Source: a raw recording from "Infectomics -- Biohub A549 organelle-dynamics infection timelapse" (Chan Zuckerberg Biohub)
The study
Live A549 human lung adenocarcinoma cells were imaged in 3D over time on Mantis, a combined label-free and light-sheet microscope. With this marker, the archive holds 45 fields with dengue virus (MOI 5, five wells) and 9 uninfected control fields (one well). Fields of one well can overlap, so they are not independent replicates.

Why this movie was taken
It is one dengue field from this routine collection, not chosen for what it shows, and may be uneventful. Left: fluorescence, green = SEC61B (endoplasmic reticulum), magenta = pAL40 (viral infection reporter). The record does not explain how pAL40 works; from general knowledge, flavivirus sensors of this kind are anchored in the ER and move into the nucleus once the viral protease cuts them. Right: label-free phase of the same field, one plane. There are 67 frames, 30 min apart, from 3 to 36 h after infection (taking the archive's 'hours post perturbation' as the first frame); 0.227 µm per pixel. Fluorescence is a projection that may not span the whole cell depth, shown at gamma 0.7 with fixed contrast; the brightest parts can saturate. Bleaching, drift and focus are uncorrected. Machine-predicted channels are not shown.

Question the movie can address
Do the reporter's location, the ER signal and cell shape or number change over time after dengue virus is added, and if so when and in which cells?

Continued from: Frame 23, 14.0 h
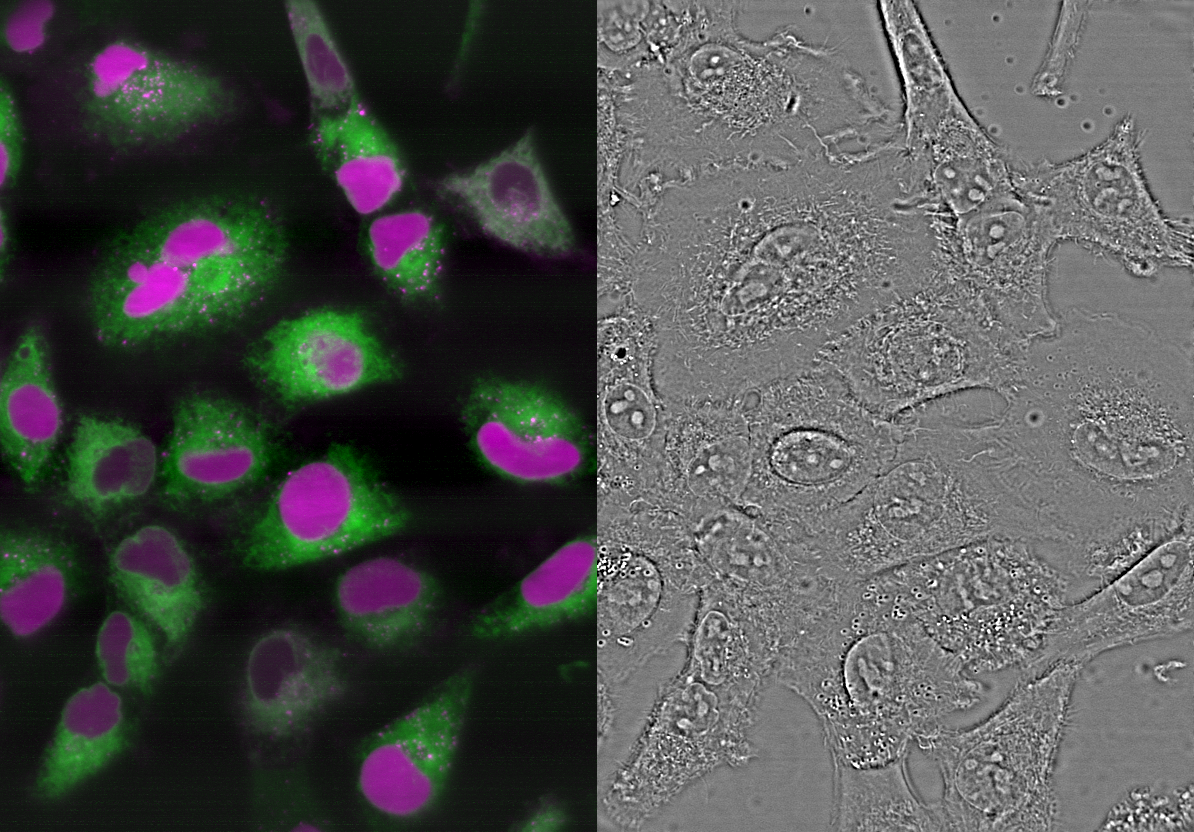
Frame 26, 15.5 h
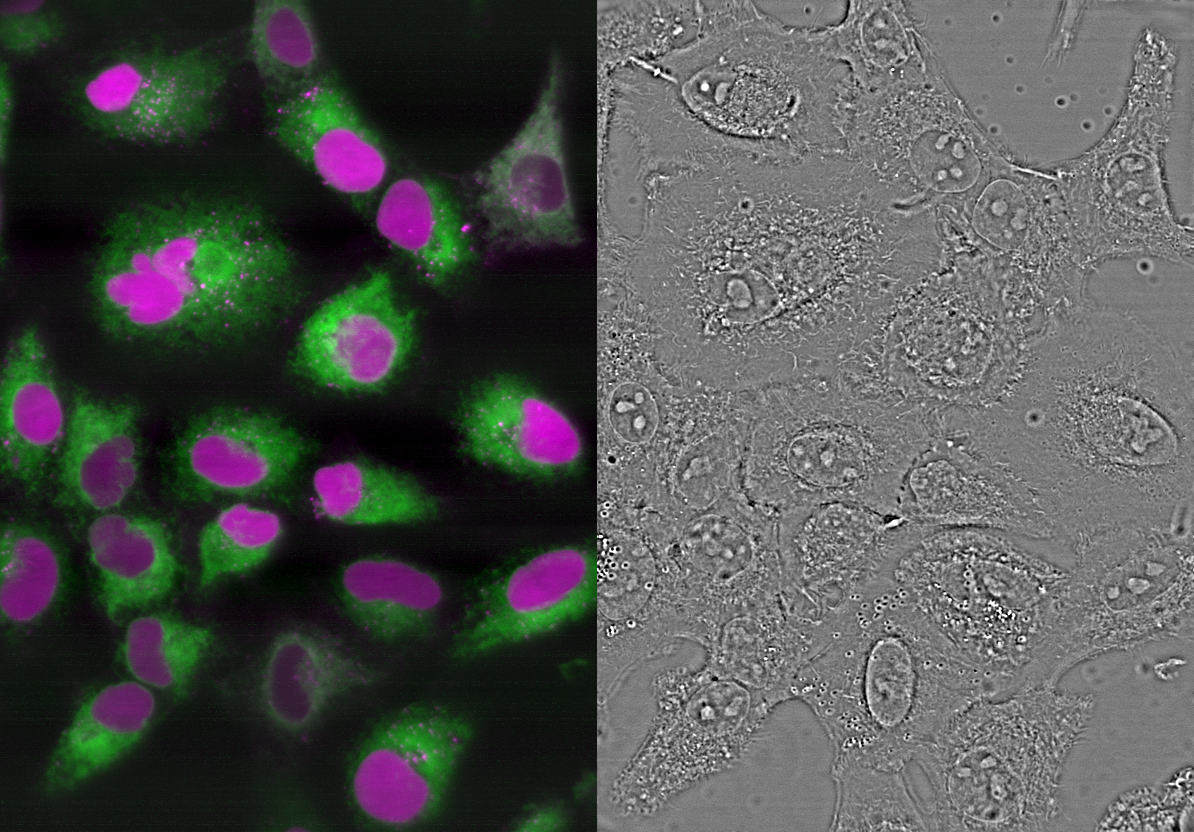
A brightly loaded triangular cell in the centre divides, giving the clearest view yet that its nuclear pAL40 is soluble. Its nucleus is intact at 14.5 h. By 15.0 h pAL40 fills the cytoplasm, reaching edges where SEC61B is sparse, and both signals avoid a dark central mass, probably condensed chromosomes. Once the nuclear envelope broke down, the freed reporter evidently spread beyond the ER. By 15.5 h two daughters have bright, still irregular nuclei, so import is fast; their signal is largely inherited and says little about new protease activity.

Non-dividing cells are more informative. The pale cell above the puncta-rich sisters gains nuclear pAL40, and the central SEC61B-rich cell brightens modestly. The other pale motile cell and the pale lower cell stay dim, so timing or reporter level still differs between cells.

The folded nucleus rearranges its lobes beside a persistent round SEC61B-dense patch, possibly local ER remodelling but not specific to dengue. I see no death.

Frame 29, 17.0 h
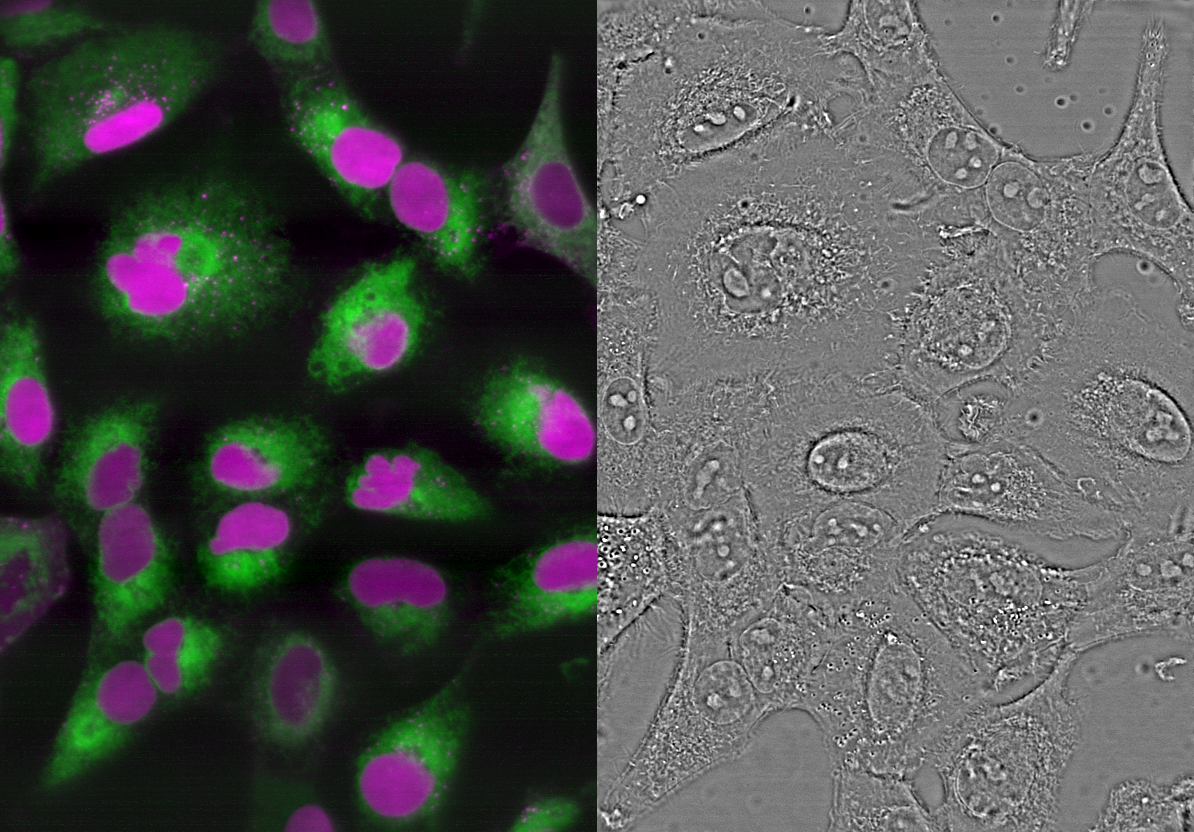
The reporter's nuclear rise now reaches the last pale cells. Next to the puncta-rich sisters, the remaining pale motile cell gains about half again in nuclear pAL40 from 15.5 to 17.0 h without dividing, so its earlier dimness was partly delay. The pale lower cell remains the dimmest, but its nucleus has also begun to brighten since about 15 h. Delayed protease activity fits best, because nuclei in uninfected fields of the same age do not brighten.

A loaded cell at the field's left edge probably enters mitosis: its nucleus is intact at 16.5 h, but by 17.0 h it has contracted, with pAL40 spread through the cytoplasm around an irregular dark centre. Nuclear rupture or early death remains possible until daughters appear.

The triangular cell's daughters diverge. One nucleus smooths and enlarges, while the other becomes increasingly lobed yet retains pAL40, so its envelope still holds the reporter. Uneven chromosome segregation or cytoskeletal pulling could cause this.

The central SEC61B-rich cell develops clearer round gaps in its ER by 17.0 h, strengthening the vacuole reading, though not a viral cause. Elsewhere the ER remains intact.

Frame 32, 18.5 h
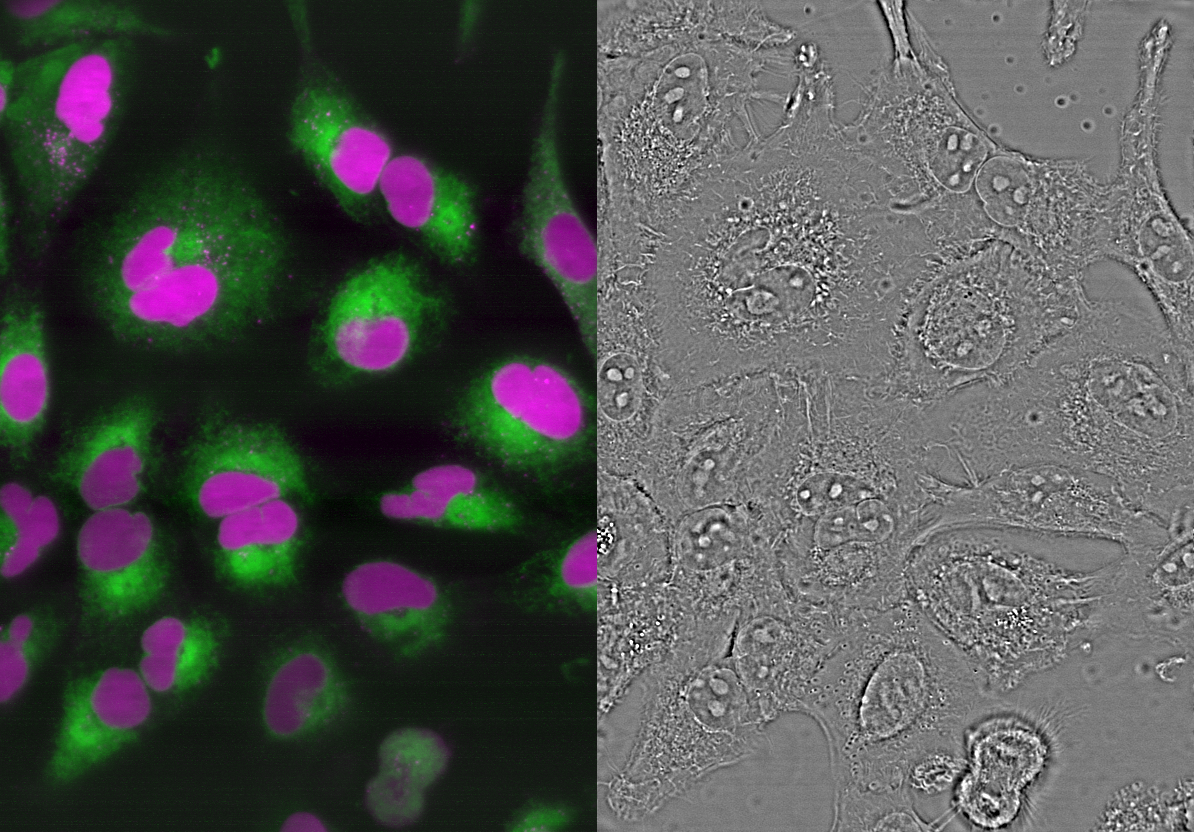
Mitosis continues in reporter-loaded cells. The left-edge cell was dividing, not dying: two bodies are visible at 17.5 h, and by 18.0 h two nuclei hold pAL40 again, though both are irregular. A loaded cell at the cluster's lower side has an intact nucleus at 17.5 h and draws in by 18.0 h. By 18.5 h it is a two-lobed body ringed by retraction fibres, with pAL40 mixed through it. Cytokinesis is likeliest, but death or detachment is not excluded, and its dimness may reflect lifting out of focus.

Other changes appear reversible. The triangular cell's lobed daughter nucleus simplifies into an elongated shape while keeping pAL40. Most round ER gaps in the central SEC61B-rich cell fade by 18.0 to 18.5 h, and the dense patch beside the folded nucleus shrinks as the lobes crowd it, weakening the case for progressive viral ER remodelling.

The last pale motile cell's nucleus keeps gaining pAL40 without dividing. By now roughly nine in ten measurable nuclei are clearly brighter than their cytoplasm, while the ER-like cytoplasmic pool has become faint, as expected if the reporter is being moved rather than made in greater amounts.

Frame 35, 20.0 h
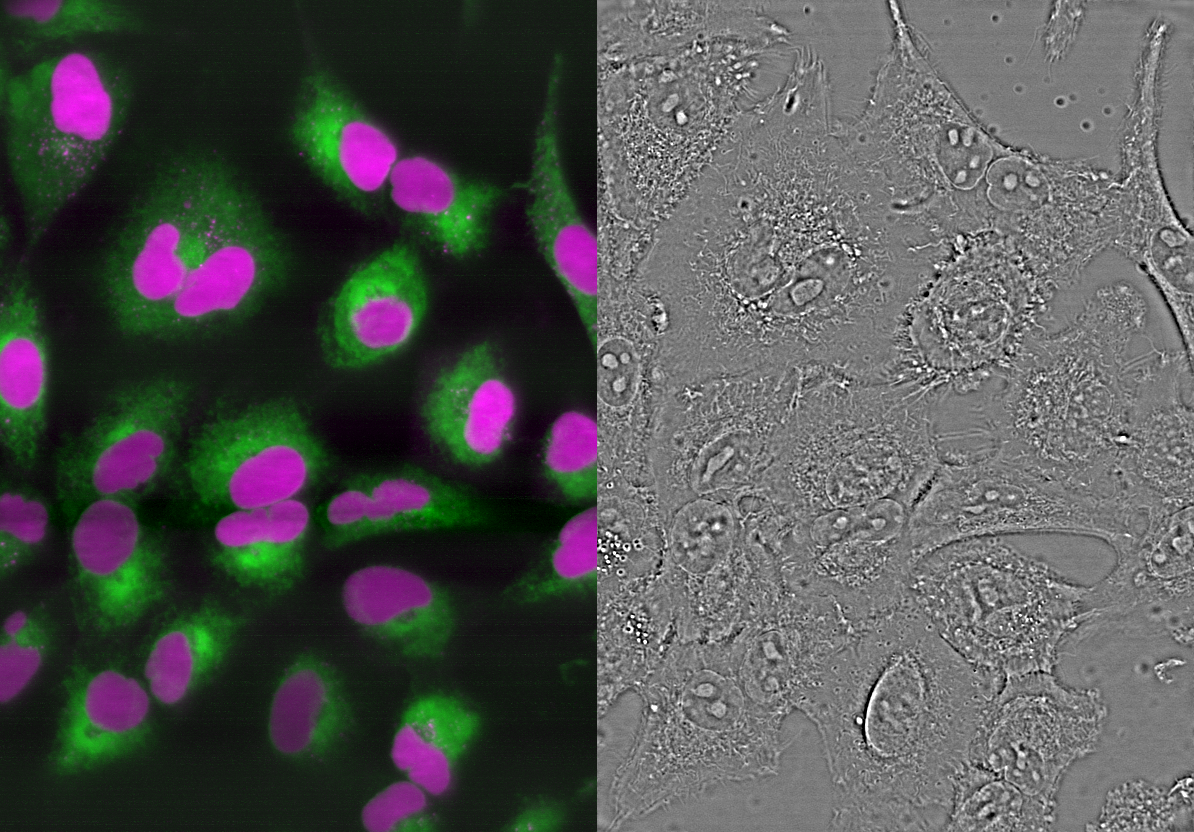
Mitosis continues, and it keeps reshuffling a soluble pAL40 pool. The two-lobed lower cell was in cytokinesis: by 19.0 h it is two cells with pAL40-loaded nuclei, and they spread by 20.0 h, so death or detachment was the wrong alternative.

A brightly loaded cell above the narrow cell with the lobed nucleus has an intact nucleus at 19.0 h. By 19.5 h it has pulled in over retraction fibres, and pAL40 fills the cell, including a central zone that SEC61B avoids, probably the spindle and chromosomes. By 20.0 h two bright nuclei stand there, so breakdown, division and re-import took about an hour or less. Their brightness is again largely inherited.

The central SEC61B-rich cell contracts, respreads and contracts again around an intact nucleus, suggesting cyclic contractility rather than mitosis or death. Small ER gaps persist beside its nucleus.

Several nuclei that are not dividing still gain pAL40 slowly, among them one puncta-rich sister and the triangular cell's upper partner. The pale lower cell remains dimmest but is about a quarter brighter than at 18.5 h, so reporter is still arriving. Only the large upper nucleus comes close to the display limit.

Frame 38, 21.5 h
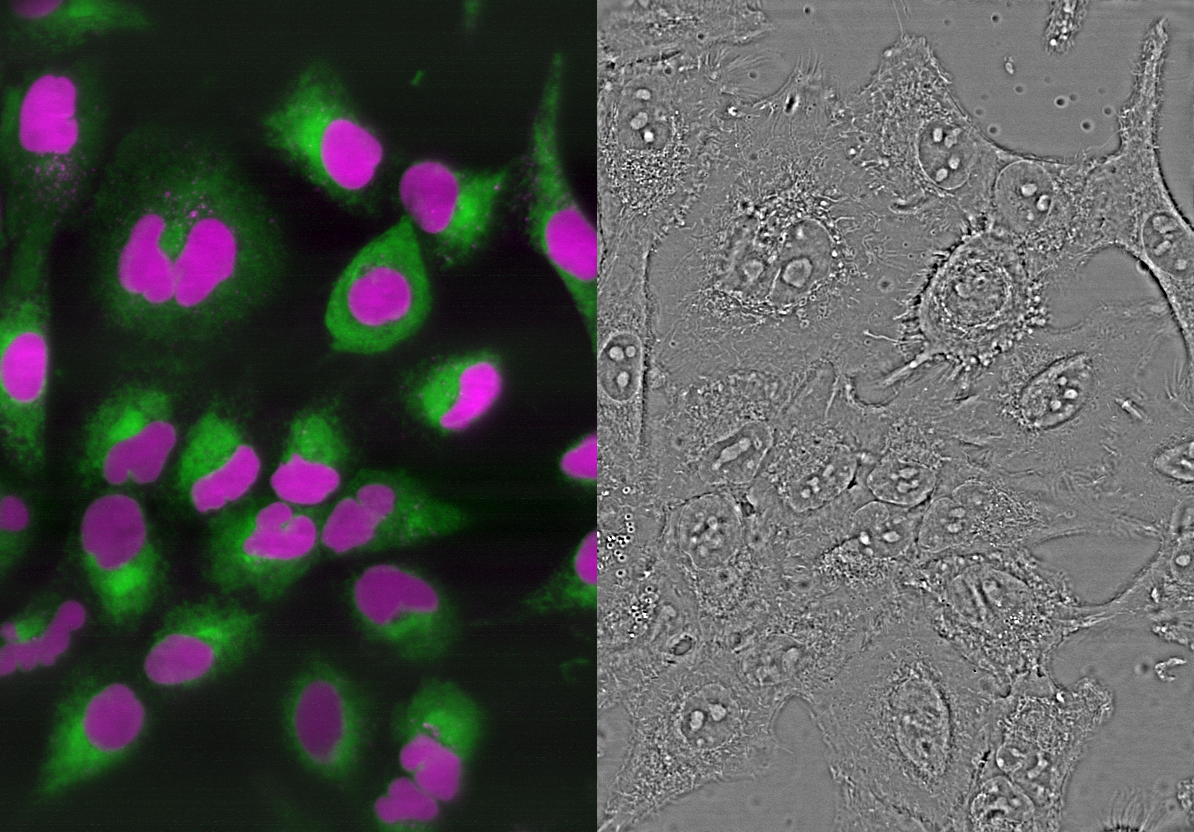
Another loaded cell in the middle of the cluster divides, and this one resolves the reporter's return to the nucleus. Its nucleus is intact at 20.0 h. By 20.5 h the cell has contracted over retraction fibres, with pAL40 throughout the cytoplasm and SEC61B excluded from the chromosome zone. At 21.0 h two daughters have re-formed nuclei but still hold a faint pAL40 haze in their thin margins; by 21.5 h the haze has gone and the nuclei are brighter, so import finishes as they spread.

Several non-dividing nuclei become more indented or lobed while retaining pAL40, and some, like the crescent-shaped one to the right of the cluster, curve around compact ER. Zika is known to cause such juxtanuclear ER crowding, but folded nuclei were present at 3 h and the narrow cell's lobes come and go, so contractility or crowding may suffice.

The central SEC61B-rich cell loses its ER gaps as it contracts with a rounder, intact nucleus, possibly preparing for mitosis. I see no death.

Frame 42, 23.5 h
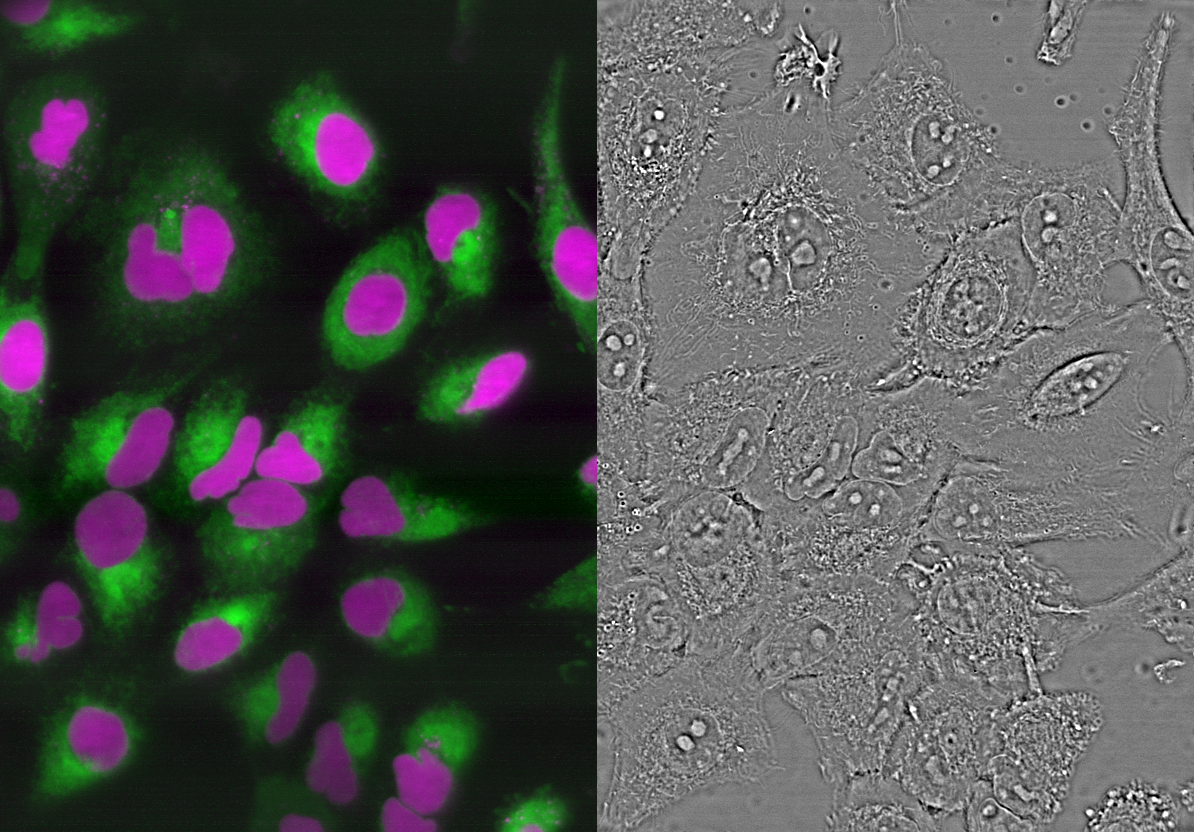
The palest non-dividing cell, at the lower side of the cluster, now divides, so even this low-reporter cell still completes mitosis. Its nucleus is intact and rounder at 22.0 h. By 22.5 h the cell is a thick two-lobed body on retraction fibres, its ER around a dark centre and its pAL40 weak, partly because it probably rose out of focus. By 23.0 h two spread daughters hold moderate nuclear pAL40, about what their mother had, so the signal looks inherited.

The large upper nucleus and the folded nucleus now begin to dim without dividing, while a bright nucleus at the left edge holds steady. Uniform bleaching cannot explain that difference, so breakdown or a smaller supply of reporter in some cells is possible.

The central SEC61B-rich cell respreads with one intact nucleus, so its contraction at 21.5 h was not preparation for mitosis.

ER indents some nuclei: a compact SEC61B focus reappears in the cleft of the folded nucleus, and the upper right motile cell's nucleus curves around dense ER by 23.5 h. Yet the lobed nucleus at the cluster's right side smooths out, so cytoskeletal force remains as plausible as viral ER remodelling. A compact, granular cell has appeared at the lower edge; its state is unclear. I see no definite death.

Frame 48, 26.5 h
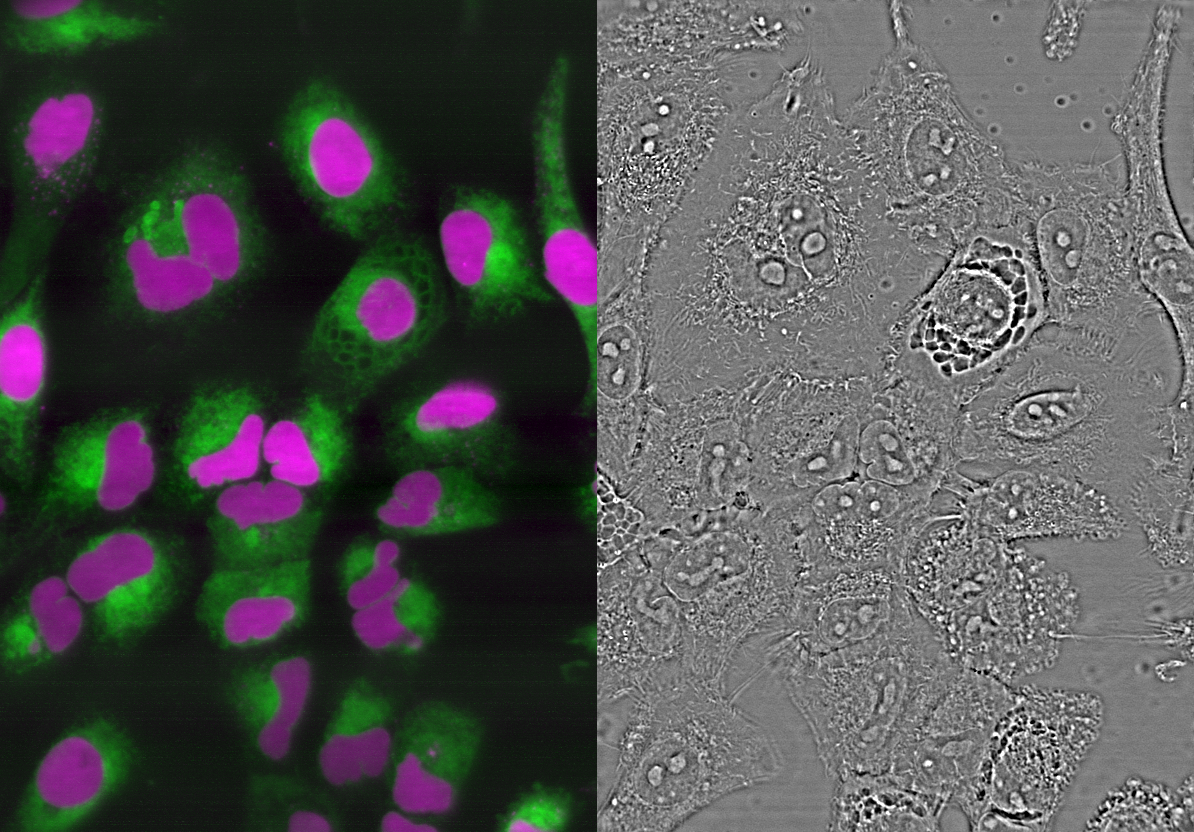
The ER of several cells now changes strongly, with rapid vacuolation as the first candidate cytopathic effect. The SEC61B-rich cell right of the folded nucleus, probably the one whose gaps came and went, has small peripheral gaps by 24.5 h, less obvious at 25.5 h. By 26.0 to 26.5 h, large, apparently fluid-filled vacuoles ring its nucleus, which shrinks but keeps its pAL40. SEC61B outlines them as a honeycomb, which fits swollen ER or ER squeezed between endosomal vacuoles. Zika is known to cause ER-derived vacuolation (PMC6971992), so viral ER stress is plausible, though earlier gaps reversed. Similar vacuoles appear in cells at the left and lower edges, but I find no such honeycomb in uninfected fields, which argues against imaging stress alone.

In the folded nucleus's cleft, the SEC61B focus grows into several rounded bodies, reviving the case for local ER remodelling. This nucleus continues to lose pAL40 at an unchanged area, so it is not simply flattening.

A loaded lower-right cell rounds at 25.0 h, its pAL40 dispersed, and divides by 25.5 h; both daughters re-form loaded, irregular nuclei. I see no definite death.

